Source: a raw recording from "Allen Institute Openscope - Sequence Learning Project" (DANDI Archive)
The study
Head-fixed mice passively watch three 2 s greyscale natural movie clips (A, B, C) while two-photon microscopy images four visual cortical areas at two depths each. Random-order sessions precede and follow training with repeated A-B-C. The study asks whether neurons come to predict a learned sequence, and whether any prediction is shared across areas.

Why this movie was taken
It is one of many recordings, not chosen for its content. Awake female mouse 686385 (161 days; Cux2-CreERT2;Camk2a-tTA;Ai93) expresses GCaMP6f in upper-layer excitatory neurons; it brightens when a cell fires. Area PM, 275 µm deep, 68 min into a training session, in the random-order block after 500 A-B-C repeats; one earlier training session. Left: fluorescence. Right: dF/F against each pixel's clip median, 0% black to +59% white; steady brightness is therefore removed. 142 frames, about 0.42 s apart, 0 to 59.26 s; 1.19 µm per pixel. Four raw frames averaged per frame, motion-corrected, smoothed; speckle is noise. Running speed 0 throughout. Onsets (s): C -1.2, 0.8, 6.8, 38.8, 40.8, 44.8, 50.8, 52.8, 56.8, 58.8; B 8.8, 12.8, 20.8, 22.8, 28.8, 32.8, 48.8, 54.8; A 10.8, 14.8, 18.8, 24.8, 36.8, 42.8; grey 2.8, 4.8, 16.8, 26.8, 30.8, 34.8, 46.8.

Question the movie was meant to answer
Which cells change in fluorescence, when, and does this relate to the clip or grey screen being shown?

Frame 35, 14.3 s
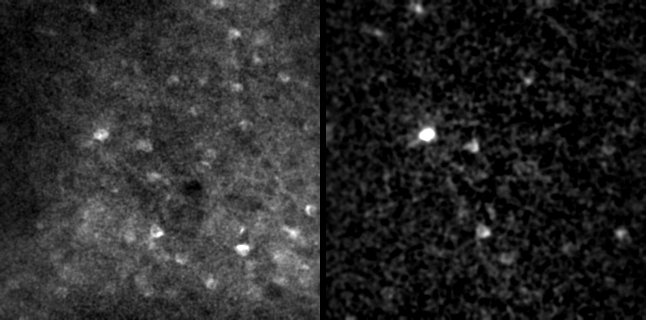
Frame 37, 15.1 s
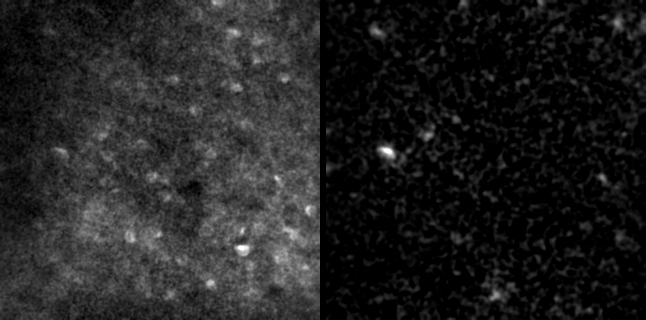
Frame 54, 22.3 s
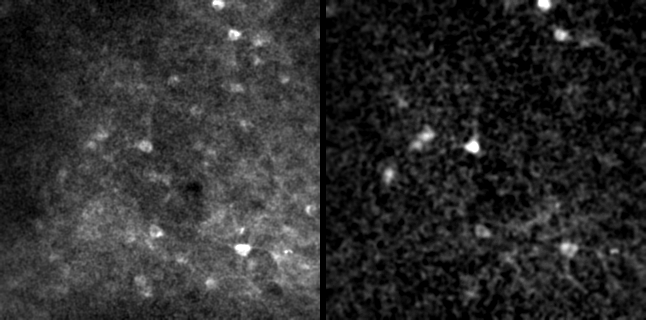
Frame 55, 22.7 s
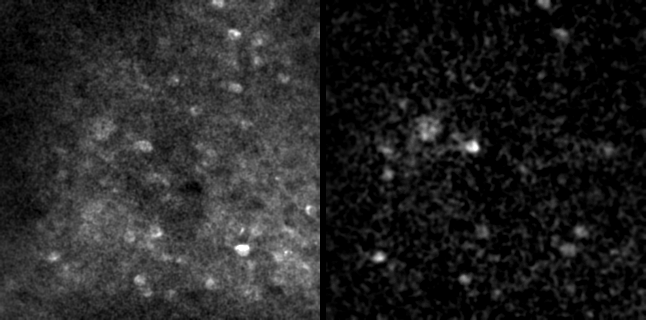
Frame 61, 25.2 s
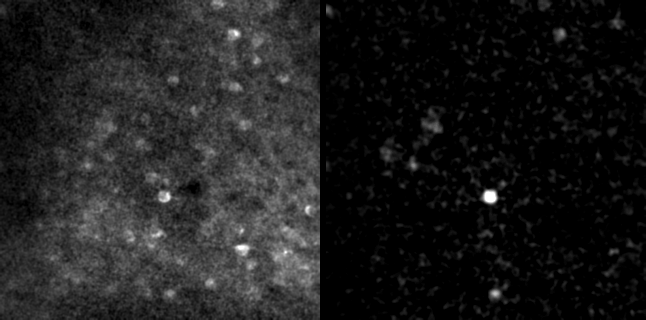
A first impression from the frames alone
Two lower B-responsive neurons alternate between presentations, perhaps following what preceded B. Seen: the lower-edge neuron fires 1.2-1.5 s into the Bs at 10.1, 30.3 and 34.0 s, which followed C, grey and grey. The neuron just below the gap is raised in the Bs at 14.3, 22.3-22.7 and 23.5 s, which followed A, A and B. In the sampled frames neither takes the other's trials. A left-side cell is active with the lower-edge neuron at 10.1 and 34.0 s. The notes treat such changes as skipped trials. Inference: the same B content may recruit different subsets depending on the previous image or on how expected B was. The split was found afterwards, rests on six trials, and the last two Bs (after grey and C) fit neither cell clearly. Chance or drifting state remains likely.

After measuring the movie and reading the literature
Two B-responsive neurons, but not really taking turns
Two neurons that seemed to share out repeats of the same film clip according to what came before it in fact fire together on three of the eight repeats, and the apparent rule cannot be told from ordinary trial-to-trial variability or a passing change of state.

When a mouse sees the same short clip again and again, a cortical neuron rarely answers every time. The first reader noticed two neurons in area PM that appeared to divide up the presentations of clip B: one firing when B followed C or grey, the other when it followed A or B.

The decisive test, sorting all Bs of the random blocks by predecessor, cannot be run on one minute. Here predecessor is also inseparable from time, because the three Bs after A or B are consecutive.

The named events are real. The lower-edge cell (P) reaches 40, 55 and 37% dF/F in the Bs after C, grey and grey, and the cell below the gap (Q) 20-64% in the Bs after A, A and B, against 3% noise. The still frames underplayed P's weaker responses: P also fires, at 12-21%, in 3 of 3 of Q's strong trials. Overall P responds in 6 of 8 Bs, Q in 4, with 3 shared. Q is at noise in P's strong trials, and above a 25% threshold no trial is shared, so a contrast in strong responses stands. Q is only marginally tuned to B (p 0.055) and also fires in A; P is a solid B cell (p 0.002).

Does the predecessor matter? P alone shows no significant effect (p 0.36); its two failures follow grey and C. Against my reading, Q reaches p 0.018, the P-Q interaction p 0.054, and this grouping of trials gives more split pairs than any other (55 of 701). None is corrected for the split having been chosen after looking. The excess comes from two cells and vanishes without them (16 of 628, mean 22), and single cells are at chance, 2 of 38 against 1.4. A passing state change across those consecutive trials would also fit (inference).

The same plane, filmed three days earlier in the fixed A-B-C block, allows both cells to be matched (local correlation 0.86 and 0.93). Every B there follows A, yet P ranges from 2 to 92% and Q from 5 to 63%, and they fire together in 4 of 10 Bs, about as chance predicts (3.5). Large variation therefore occurs without any change of predecessor. It is another day and block, so it does not exclude a history effect.

The best account is unreliable, variable-gain responses, as described for natural movies in mouse V1 (PMC8397750, opened); nothing beyond another area is left as new. Context effects and slow drift were examined in V1 by PMC10849505 (opened). No source paper was found, and the record reports no such result. The cause of the variation is untested.

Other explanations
1. Slow state or excitability change, about 17%. For: the trials form one contiguous stretch; Q's activity clusters at 22-26 s and carries on into the following A; other contiguous triples give comparable pair counts (43 and 45 for two of them). Against: no state measure apart from running, which was 0 throughout. Inferred.
2. Predecessor- or expectation-dependent recruitment, about 6%. For: Q's three strong B responses all follow A or B (p 0.018), interaction p 0.054, top-ranked labelling for pairs. Against: P fires in all three of those trials; Q has a weak response after grey and fires in A; P is often strong after A in the fixed block (45-92% in 5 fully filmed Bs); single cells at chance. The fixed block is another day and context, so it weakens but does not exclude this rival.
3. Artefact, about 2%. Four raw frames are averaged (0.42 s), which can merge spikes and shift peaks by one frame but cannot move a response between 2 s trials. dF/F against the clip median removes only steady brightness; I used the left panel. Values were stable to ROI radius and surround weight, cells are well separated. Showing selected still frames did produce the apparent exclusivity, by leaving out P's weaker frames.

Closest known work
Nearest: PMC8397750 (opened in passages): mouse V1 layer 2/3 neurons respond to repeated natural movie clips in sparse, precisely timed but stochastic episodes with variable gain. Same: P fires at about 1-1.5 s into B with variable amplitude. Differs: V1 not PM, emphasis on weeks. Left as new: nothing beyond another area and two example cells.
PMC10849505 (opened in passages): layer 2/3 V1 training on ABCD sequences; some cells labelled selective with sequence context, decoders tell the same image in different contexts though slow drift is considered; no significant substitution error. Same: asks whether sequence context matters to the response. Differs: V1, short image elements, many trials.
PMC8397766 (abstract only): drift of natural-movie responses across sessions. PMC2785877 and PMC2860500 (abstracts only): earlier stimuli influence or remain decodable in visual cortex responses.

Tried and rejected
Strict mutual exclusion: rejected, 3 of 8 Bs shared at a 10-12% threshold, though 0 of 8 at 25%; at that high threshold 6 of 28 cell pairs are exclusive, so it is not rare. Predecessor split in P: p 0.36. Pair interaction: p 0.054, not corrected for selection. Excess of split pairs, 55 of 701 and top of 56 labellings: traced to two cells, gone without them. Excess of split single cells: chance. Contamination: ROI and surround varied, events unchanged. Cell matching: whole-field r 0.77; local r 0.86 (P), 0.93 (Q) at the same shift. The script in a check stopped at an empty final window after printing the values used.

